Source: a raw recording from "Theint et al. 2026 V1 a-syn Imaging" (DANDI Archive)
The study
Lewy body dementias involve alpha-synuclein aggregates in cortical neurons and impaired visual perception. The authors injected primary visual cortex (V1) of Thy1-jRGECO1a mice with alpha-synuclein pre-formed fibrils, which seed aggregates, or a control solution, and imaged the awake mice through a cranial window over the following months.

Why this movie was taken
It is one of many recordings made to compare spontaneous and visually evoked activity. Mouse 967, head-fixed before a black screen with no visual stimulus, 2 months after injection; the file does not say which injection. Upper layers of V1. The red calcium indicator jRGECO1a brightens in neurons and their processes when they fire; it does not report aggregates. Left: fluorescence. Right: the same field as rise above each pixel's 30th percentile in this clip (black 0%, white +64%); faint flickering grain is photon noise. Pixels 1.1 µm. The 59.6 s clip is an excerpt (raw frames 2050-2649 of 3000, 10 per s), four averaged per frame, so 0.4 s apart. Frames were rigidly aligned (shifts up to 8 raw pixels); motion in depth remains, and bleaching is uncorrected. Orientation may be rotated or mirrored.

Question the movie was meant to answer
Which neurons are active without visual stimulation, how often, and do they fire separately or together?

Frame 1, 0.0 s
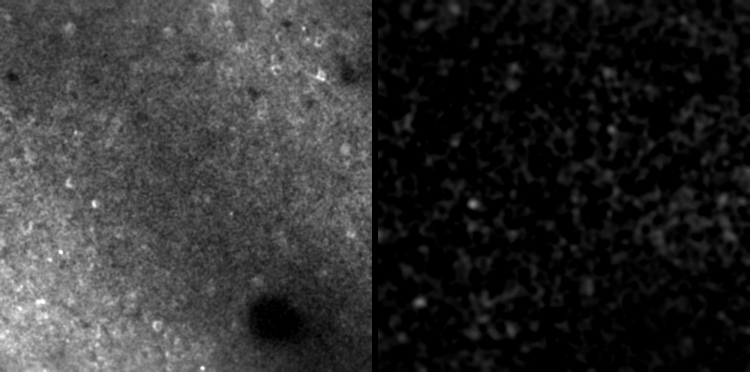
The upper layers of V1 are nearly quiet at this moment: no cell body stands out as firing strongly, and above the photon noise only a few small spots are weakly raised. The two clearest coincide with compact bright structures in the fluorescence view, which could be small processes or parts of cells; slight motion in depth could also brighten them.

The Thy1 promoter drives jRGECO1a mainly in excitatory pyramidal neurons. When such a neuron spikes, calcium enters through voltage-gated channels, binds the indicator and brightens it. In anaesthetised Thy1-jRGECO1a mice, V1 signals halved within about 0.11-0.18 s of the last visual response peak (PMC6181368), so a 0.4 s frame catches bursts better than single spikes, and a cell bright for several frames is probably still firing. A few somata show as rings because the indicator is largely kept out of the nucleus. The diffuse glow between them is neuropil, the mesh of dendrites and axons. The large round void is probably a blood vessel crossing the plane, since blood carries no indicator. Some bright puncta may be indicator held in lysosomes, known for jRGECO1a (PMC4846379), and need not mean activity.

With only a black screen in view, activity should come mostly from recurrent cortical input and brain state. The test is whether neurons fire singly or together. Aggregates are not visible here, and the injection is unknown.

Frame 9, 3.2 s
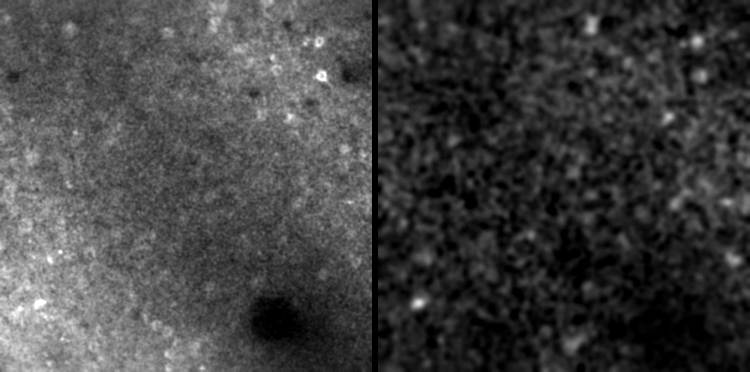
Individual neurons are now firing in brief, scattered bursts, sometimes several in the same frame. At 0.4 s one soma lit up strongly. At 0.8 s four well-separated somata rose together while the neuropil stayed at baseline, and by 1.2 s all four had weakened, as brief bursts would. Steady bright puncta kept their brightness, so a large shift in depth is unlikely, but the four outlines appeared only with the signal. At 1.2 s a different soma, near the large vessel, was raised. Another, weakly raised at 2.0 s and strong at 2.8 s, was back near baseline at 3.2 s, again like a short spike burst.

The neuropil also rose from 1.6 s and is still raised now, slightly more around the far vessel. This probably reflects more shared synaptic and axonal activity, perhaps a change in arousal, with sparse somatic firing on top. However, the tissue blurs and the steady puncta dim at 2.0 s, and different rings are sharp afterwards, so movement in depth may contribute to both. The four cells at 0.8 s are a coincidence worth noting, but one frame does not show synchrony.

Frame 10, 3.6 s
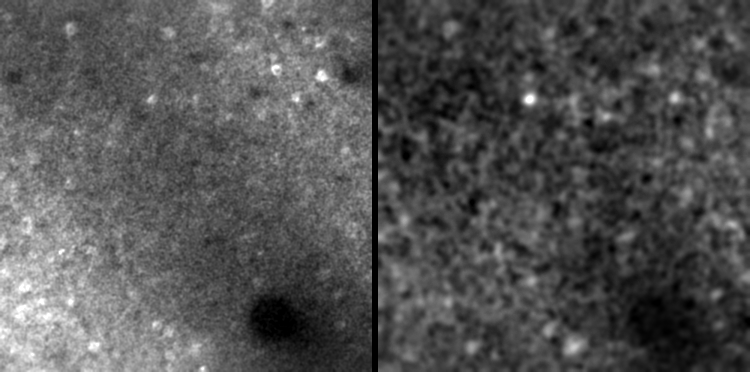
The cortex probably moved in depth over this 0.4 s, so much of this change cannot be read as firing. Across the field, one set of cell profiles replaces another. The compact structure that was bright at 3.2 s is gone from the fluorescence view as well as the activity view, other small profiles have appeared around it, and near the far vessel one soma has lost its dark nuclear centre while another ring has come into focus. That weakens the idea that the compact spot's returns reflect activity; it may simply be entering and leaving the plane.

The neuropil glow has now also risen on the side where that spot lay, while the vessel lumen stays dark. Shared synaptic and axonal activity could do this, but so could a plane richer in labelled processes. In other mouse V1 recordings, body movement goes with arousal and raised activity, so both may be happening. One isolated soma brightens strongly, possibly a burst; its neighbours do not join it.

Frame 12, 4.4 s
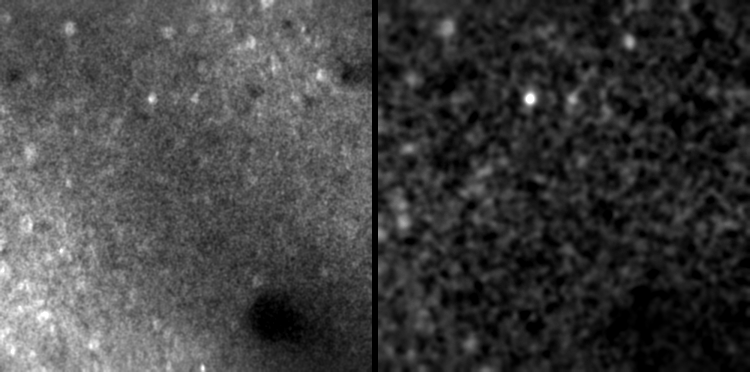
The shared activity is probably subsiding, while one isolated neuron keeps its signal raised. At 4.0 s the neuropil was still bright and several separate cells stood out in the same frame, including one beside the far vessel and two neighbouring rings at the edge of the field. By 4.4 s the neuropil has dropped across nearly the whole field and most of those cells have dimmed.

A fall this broad within 0.4 s could reflect waning synaptic and axonal input as the indicator releases calcium. However, one of the two rings has also vanished from the fluorescence view and other profiles have changed, so the plane has probably shifted again. The joint brightening at 4.0 s is therefore not firm evidence of synchrony.

The isolated cell has stayed bright for three frames while the tissue around it changed, and is now clearer in the fluorescence view. That makes repeated spiking more plausible, though movement could still contribute. Its persistence as the neuropil falls suggests firing partly independent of the population.

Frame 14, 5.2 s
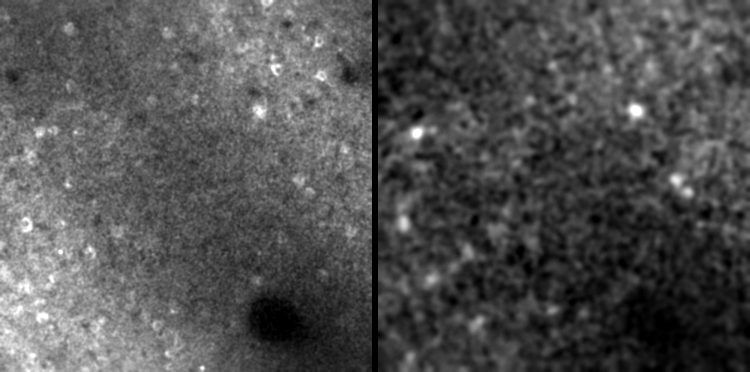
The neuropil may be entering a second wave of shared activity, with a handful of separate neurons bright at the same time. At 4.8 s it had subsided to about 5% above baseline, near its level before the first peak, and the isolated cell had dropped to a weak signal, ending the burst suspected earlier. By 5.2 s the neuropil has risen again, most strongly around the far vessel, where it is about 24% above baseline. One soma there, an adjacent pair nearer the field edge and at least one cell on the opposite side stand out together.

Motion in depth still confounds the comparison, because at 4.8 s several profiles changed and steady bright puncta dimmed; by 5.2 s the puncta have recovered, so the tissue is probably back near its usual plane. The sharpest rings near the far vessel are hardly raised above baseline, so coming into focus does not by itself produce a strong signal there. This makes real firing by the bright soma more plausible, but one shared frame cannot show synchrony.

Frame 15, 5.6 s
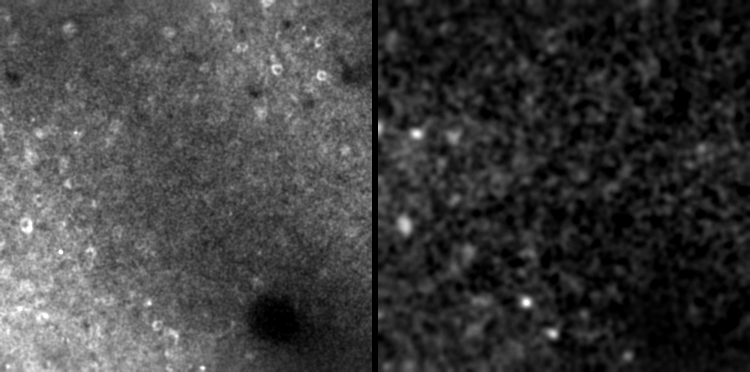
The second wave is brief: within 0.4 s the neuropil has fallen from about 16% to 7% above baseline, most steeply around the far vessel, and the bright soma and adjacent pair there have dropped nearly to baseline. In other Thy1-jRGECO1a mice the signal in V1 halves in under 0.2 s (PMC6181368), so calcium clearance after the cells stop firing could account for this. The rings near that vessel have changed from broken to complete outlines, which indicates some shift in depth, but steady bright puncta keep their brightness and the bright soma remains as a faint profile. The 5.2 s rise can therefore be a real, short population event, with movement adding a little.

On the opposite side, one small soma stays raised, though weaker, and a ring-shaped neuron holds its signal and has become clearer, so these two probably kept firing as the neuropil quietened. Two new small spots, further toward the large vessel, match profiles newly sharp in the fluorescence view, and may simply have entered the plane. The active cells near the far vessel do not persist as a group.

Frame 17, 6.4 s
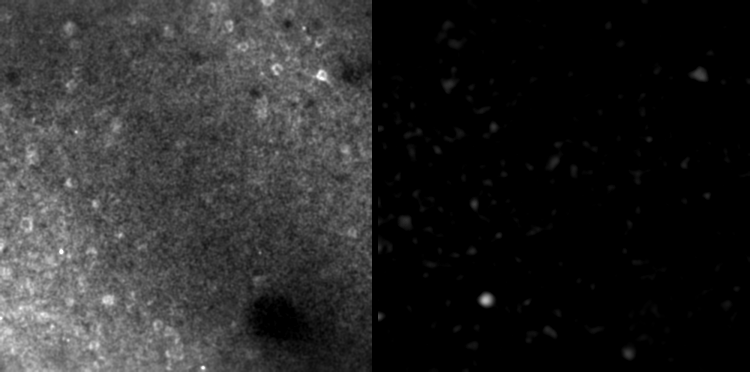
One neuron fires a strong, brief burst while the population around it stays quiet, the clearest solitary event so far. Its soma, at most faintly raised at 5.6 s, is the brightest object in the field at 6.0 s and has dimmed by 6.4 s but is still well above baseline. A rise within one frame and a slower fall fit a short train of spikes followed by calcium clearance. Most nearby rings and spots kept their outlines as it lit up, so a shift in depth alone is an unlikely cause.

The neuropil keeps falling and is at its lowest at 6.4 s, so this cell fired without a visible rise in shared activity. Some profiles change at 6.4 s, so movement may have added to the fall. The small spot beside the cell, present since 5.6 s, vanishes then, supporting the idea that it passes through the plane. The ring near the far vessel brightens modestly and shows a tapering process, from weak firing or better focus.

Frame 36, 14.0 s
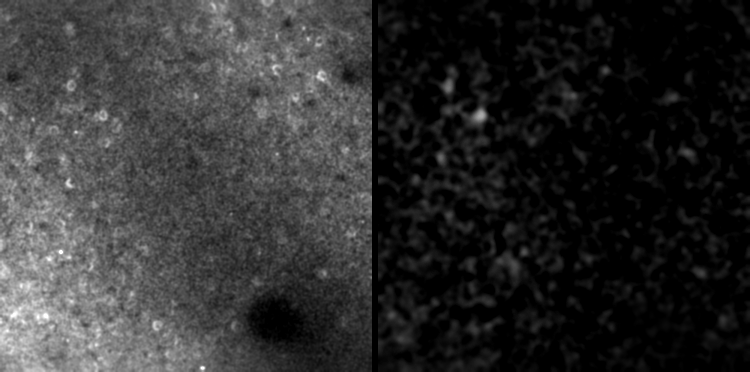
The cortex moves from its deepest silence into low, patchy activity, with different neurons prominent at different times. The neuropil reaches its lowest at 6.8 s, about 14% below baseline, and stays low to 7.6 s; steady bright puncta keep their brightness meanwhile, so this looks like lost activity rather than a shifted plane. At 8.0 s the neuropil steps up across the field and the neuron from the solitary burst lights up again, about as strongly as before but through 9.2 s. The indicator clears faster than that, so this cell probably kept spiking for over a second.

The neuropil then stays near baseline, with a small rise at 11.2-11.6 s, when another soma is very bright and several scattered cells are raised with it. This suggests shared recurrent input or arousal recruiting a minority of neurons. By 12.8 s it has dropped, a different ring toward the far vessel is raised, and at 13.2 s the field is almost silent.

Now the neuropil is partly raised again, mainly on the side away from the vessels, and the soma prominent at 11.6 s and a close neighbour have both returned. That hints at co-activity, but the bright soma was also missing from the fluorescence view at 12.8 s, so the plane's return could explain some of it.

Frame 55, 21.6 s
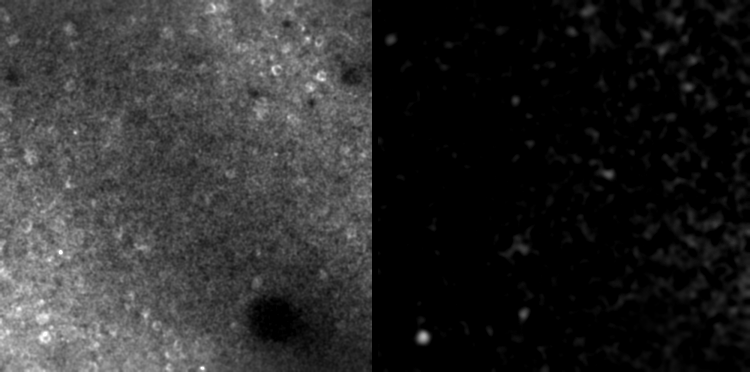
The cortex passes through repeated small rises in activity and returns to near silence, and two neighbouring neurons are raised together several times on the way. At 14.4 and 14.8 s the soma prominent at 11.6 s and a close partner are both strong, both are weaker at 15.2 s, when the neuropil is low, and both have faded by 15.6 s. Each was already visible as a ring at 14.0 s, the partner unraised, so real joint firing is plausible. They return together at 16.4 s, when the partner is the brighter, and at 17.2 s, when the first is, so their spike timing is probably overlapping rather than locked. The first soma returns at 19.2 s without its partner.

Other neurons also repeat: one at the field edge is bright from 18.4 to 19.2 s and again at 20.8-21.2 s, the second time with a soma across the field. Profiles change in the fluorescence view too, so depth shifts may exaggerate the turnover.

Neuropil wanes after 20.8 s, probably as shared input falls. At 21.6 s it is nearly silent away from the vessels and weakly raised on the vessel side, while one ring-shaped soma lights up almost alone, probably another solitary burst.

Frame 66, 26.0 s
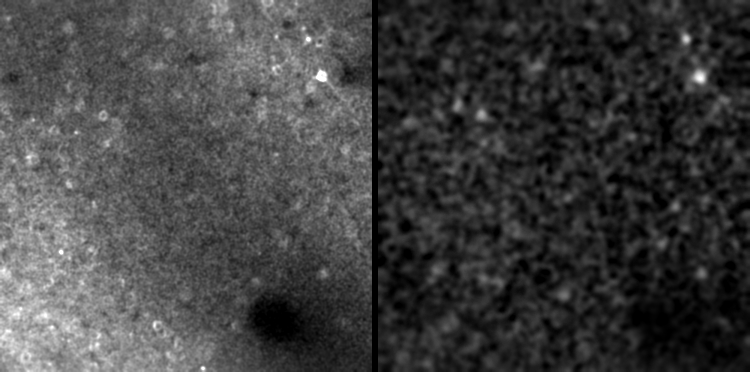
The cortex leaves its quietest moment of this stretch for an unsteady active phase, and a neuron beside the far vessel now fires what is probably a burst. Activity is almost absent at 22.4 s. The neuropil then rises and falls repeatedly, raised at 22.8 to 23.6 s, partly at 24.4 s, low at 24.0 and 25.2 s, and highest now. Shared input arriving in pulses could do this, but changing cell profiles show that depth shifts may contribute.

The far-vessel neuron was about as strongly raised at 22.8 s, weakened by 23.6 s, then strengthened over 25.2 to 26.0 s, so it probably fired twice. Its soma and tapering process were already distinct at 23.2 s with a weaker signal, so focus alone is unlikely to explain its brightness now. However, its dark centre has filled in, so part of the rise may be movement. Of two other raised cells across the field, at least one has just become a sharp ring, so their co-firing is uncertain.

The soma that lit up almost alone at 21.6 s is gone from the fluorescence view by 22.4 s. It may have left the plane, or returned to a resting brightness too close to the neuropil to see.

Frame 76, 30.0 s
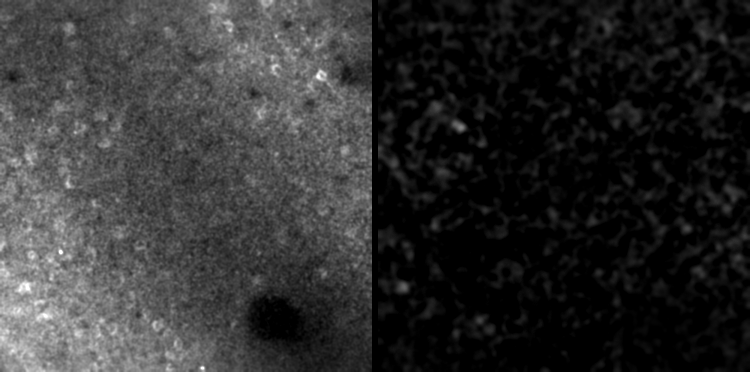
The active phase at 26.0 s winds down over about four seconds, bringing this patch of V1 back to near silence, probably as shared synaptic and axonal input wanes. At 26.8 s the neuropil is still raised and a different set of cells stands out; it then falls in steps, with only faint patches left now.

The far-vessel neuron is a dark-centred ring at 26.8 s with almost no rise. That fits calcium clearance after a burst, but its outline keeps changing, so movement remains possible.

One cell on the opposite side stays raised at 26.8 and 27.2 s as the neuropil dims, which favours real firing. A neighbour joins at 27.2 s and is weakly raised again now, hinting at intermittent activity. The strongest signal, a lone soma at 28.8 s, is gone from both views by 29.2 s. Disappearing so fast, it may have fired, moved out of the plane, or both. Turnover still dominates, with no stable co-firing group.

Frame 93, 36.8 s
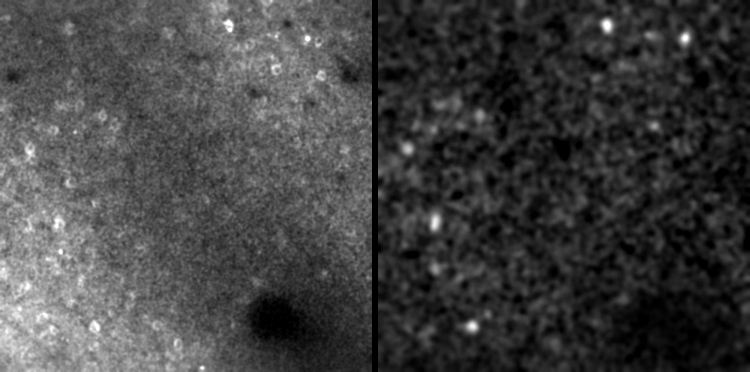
The cortex alternates between near silence and short phases of raised activity, ending with about five scattered neurons and the neuropil bright together. The neuropil is almost silent at 31.2 s, raised at 32.0-32.4 s, low at 33.6 and 35.6 s, and is now raised across most of the field. Shared synaptic input or arousal could recruit cells this way. However, the quiet frames at 31.2, 33.6 and 35.6 s share much the same cell outlines, while the active ones show others, so movement may accompany these phases and inflate them.

A soma on the far-vessel side is strongly raised at 32.4 s, again at 34.0 s when the neuropil is low, and builds over 36.4 s to its strongest now. It remains a ring in between, so repeated firing is plausible, partly with the population and partly without it. A soma across the field, bright at 32.4 s, is only weakly raised now. One of a close pair bright at 34.4 s is now a clear ring with little signal, favouring real firing then. The compact far-vessel spot appears at 31.2, 34.4 and 36.8 s regardless of neuropil, probably entering the plane.

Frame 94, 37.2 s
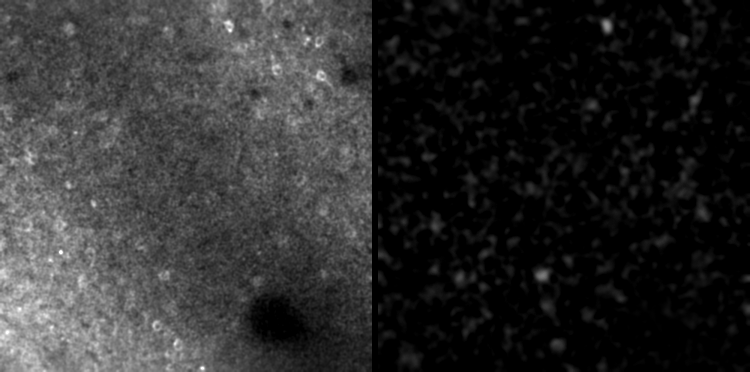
The active phase at 36.8 s ends within 0.4 s, as the neuropil falls to near silence across the whole field and most of the raised cells dim with it. Waning shared input is enough to explain this, because in other Thy1-jRGECO1a mice the signal in V1 halves in under 0.2 s (PMC6181368). Steady bright puncta keep their brightness through the step, which argues against a large shift in depth. On the side away from the far vessel, the raised cells fade from the fluorescence view as well, while other rings become distinct. A small shift could do that, but resting cells may also sink into the neuropil glow, so the five-cell brightening at 36.8 s remains possible but unproven co-firing.

The best evidence for real firing is the soma on the far-vessel side that was raised at 32.4 and 36.8 s. It keeps its outline and remains moderately raised, so it probably goes on spiking at a lower rate. The neighbouring compact spot is nearly gone, consistent with it leaving the plane. The far-vessel ring and its process are sharp without a clear signal, so that neuron is probably quiet. A weak new spot across the field matches a newly visible profile and need not be firing.

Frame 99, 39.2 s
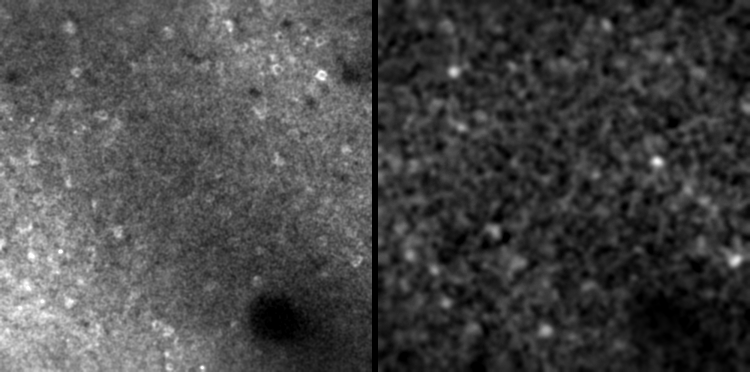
The patch of V1 falls to a quiet point at 37.6 s, then climbs into another active phase. The neuropil rises faintly at 38.0 s, first toward the far vessel, stays modest through 38.8 s, then steps up across nearly the whole field by 39.2 s. Shared recurrent input or arousal probably drives this. The far-vessel ring keeps its outline with little signal, so that neuron seems quiet, but other profiles change at the last step, and movement may inflate it.

Two somata light up at 38.8 s, before the broad rise. The one near the large vessel keeps its outline and is dimmer but still raised at 39.2 s, as expected for a spike burst with firing tailing off. The other is almost lost from both views by 39.2 s, which a depth shift or a return to a dim resting state could both explain. A neuron at the field edge beyond the large vessel strengthens over two frames, making firing plausible. Two other bright spots match newly visible profiles, so they are weaker evidence of co-firing.

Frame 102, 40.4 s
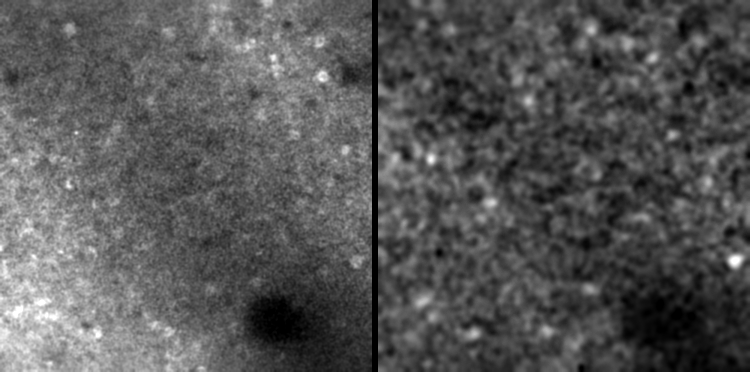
The shared activity builds across this interval, and the neuron beside the large vessel, one of a close pair, fires its most convincing burst during a slight dip. Weakly raised at 39.2 s, it is the brightest cell at 39.6 s, less bright at 40.0 s and weak now. Both outlines remain recognisable throughout, so spiking that tails off is likelier than movement. It is probably the same cell that was raised at 38.8 s, suggesting repeated bursts.

The neuropil eases only from about 12% to 9% above baseline at 39.6 s, then rises at 40.0 s, most around the far vessel, and now reaches about 18% across the field. Input spreading through the cortex could do this, but so could uneven depth motion, since many rings have blurred and steady bright puncta have dimmed. The far-vessel ring still shows no clear signal.

Several somata are raised at 40.0 s, including another near the large vessel, which then weakens with its outline faintly present. The edge neuron is bright again after fading from both views at 40.0 s, so its earlier strengthening is weaker evidence of firing.

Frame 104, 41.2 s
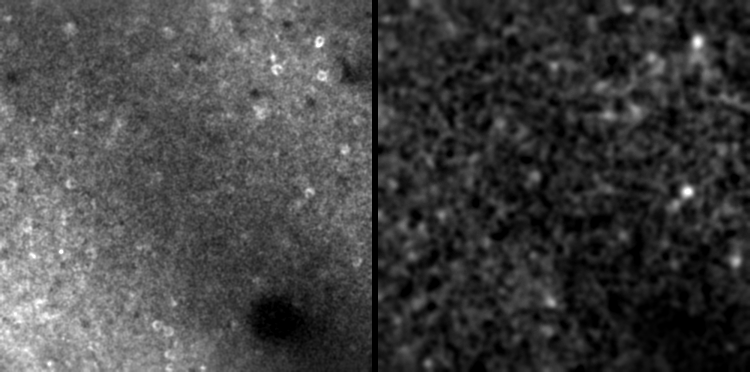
The shared activity peaks and then halves while two neighbouring neurons near the far vessel peak one after the other. The neuropil is at its highest of this phase at 40.8 s, about 19% above baseline, and falls to about 9% by 41.2 s, still clearly raised. Shared input may be waning, but several outlines sharpen in the same step, so a depth shift may hasten the fall.

One neighbour lights up strongly at 40.8 s and is nearly back to baseline at 41.2 s, though still a clear ring. The second, already a ring with less signal at 40.8 s, becomes strong at 41.2 s. The far-vessel ring stays sharp without a clear signal, so focus alone is an unlikely cause and separate spike bursts are plausible, nearby in time but not simultaneous.

The bright soma between the two vessels is weaker evidence, because its ring has only just appeared. A thin streak beside the far vessel is probably a neurite, either active or newly in plane. The edge neuron fades at 40.8 s and is moderately raised again, so movement may drive its flicker.

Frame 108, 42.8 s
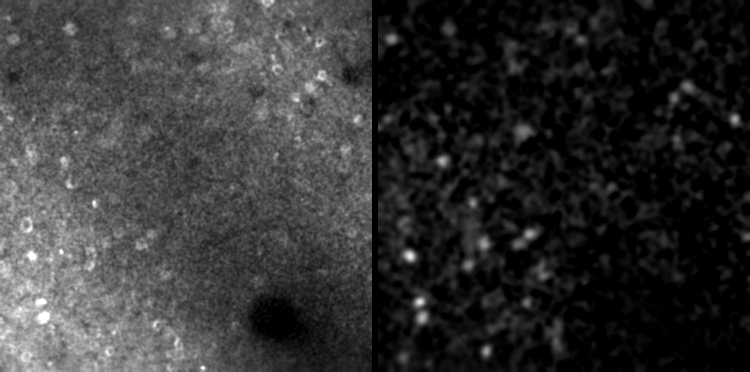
Two adjacent neurons on the side away from the far vessel fire in overlapping but staggered fashion, the clearest hint yet of local co-activity. One is strong at 42.0 s, its partner joins at 42.4 s, and both are weaker but still raised now. They persist while surrounding profiles change, so spike bursts are likely, although the partner's outline became distinct only as it brightened.

Other neurons fire separately. One of the pair beside the large vessel, already a ring with little signal at 41.2 s, bursts at 41.6 s and is much weaker at 42.0 s. A strong soma far from both vessels appears at 42.0 s in both views and is weaker but still raised at 42.4 s; that decline suits a burst, although depth motion may have brought it into view.

The neuropil rises at 42.4 s, mainly around the far vessel, where one already visible soma brightens, then weakens. Its collapse now coincides with new rings across the field, so waning input and movement may combine. The soma between the vessels lost its ring by 41.6 s, further weakening its burst.

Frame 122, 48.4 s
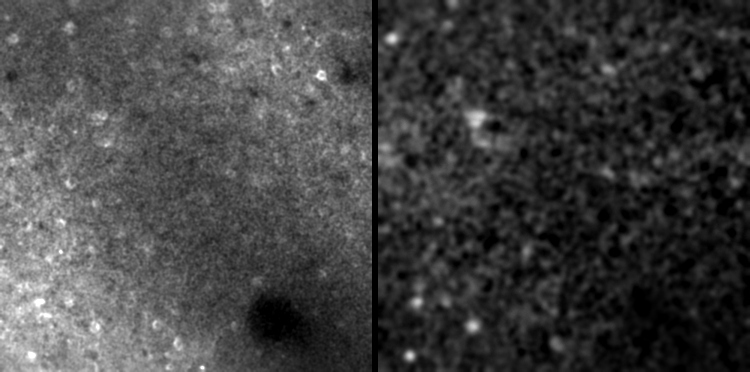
The cortex empties to near silence after a joint burst by several neurons, then enters a modest, broad rise. On the side away from the far vessel, two somata about half the field apart brighten together at 44.4 s, stay very bright through 45.2 s and fall together at 45.6 s; a third joins at 44.8 s, while the neuropil stays low. So a few cells can be active together without a large shared rise. Weak outlines of the first two are present just before and after, and steady bright puncta hold their brightness, so joint firing for about a second is the likeliest reading. One of them had already fired alone, peaking at 43.2 s and nearly fading by 44.0 s. The third changed more in the fluorescence view, so its part is less certain.

From 45.6 to 47.6 s mainly isolated cells are raised, and the soma directly beside the far vessel brightens last, peaking at 48.0 s. That cell stays bright in fluorescence at 48.4 s with little remaining rise.

The neuropil is now modestly raised across most of the field, perhaps from shared input or arousal. However, its brightest patch coincides with newly visible large profiles and adjoins a dark spot, and another soma has reappeared near the field edge, so displacement of the tissue probably contributes.

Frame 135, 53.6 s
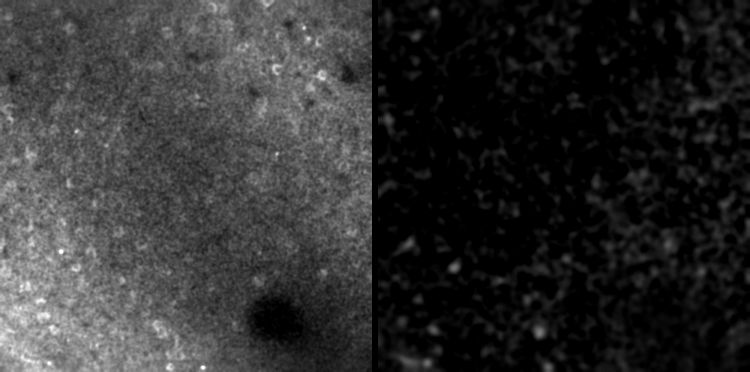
The broad rise strengthens rather than ebbing, reaching about 14% above baseline at 50.4 s and again at 52.4 s with a trough between, before the cortex falls to near silence at 53.6 s, with only weak neuropil signal on the far-vessel side. Shared input is probably rising and waning, though steady bright puncta dim at 50.0 and 52.0-52.4 s, so movement in depth accompanies part of it. The bright patch of large profiles had gone by 49.2 s.

Within this phase, small sets of neurons take turns. Two neighbours toward the large vessel are both raised at 50.0 and 51.2 s; one is the cell that burst in quiet tissue at 6.0 s. The two distant somata that fired together at 44.8 s rise together again from 51.2 s and are weaker by 52.0 s, so this pair recurs, although the last of these frames is displaced. Another soma, moderately raised at 51.2 s, becomes the brightest cell at 52.0 s. At 52.4-52.8 s two adjacent pairs light up in turn; one member remains a ring with a weak rise, while most fade from both views. Local co-activity recurs, often with changing partners, and depth shifts could create some pairings.

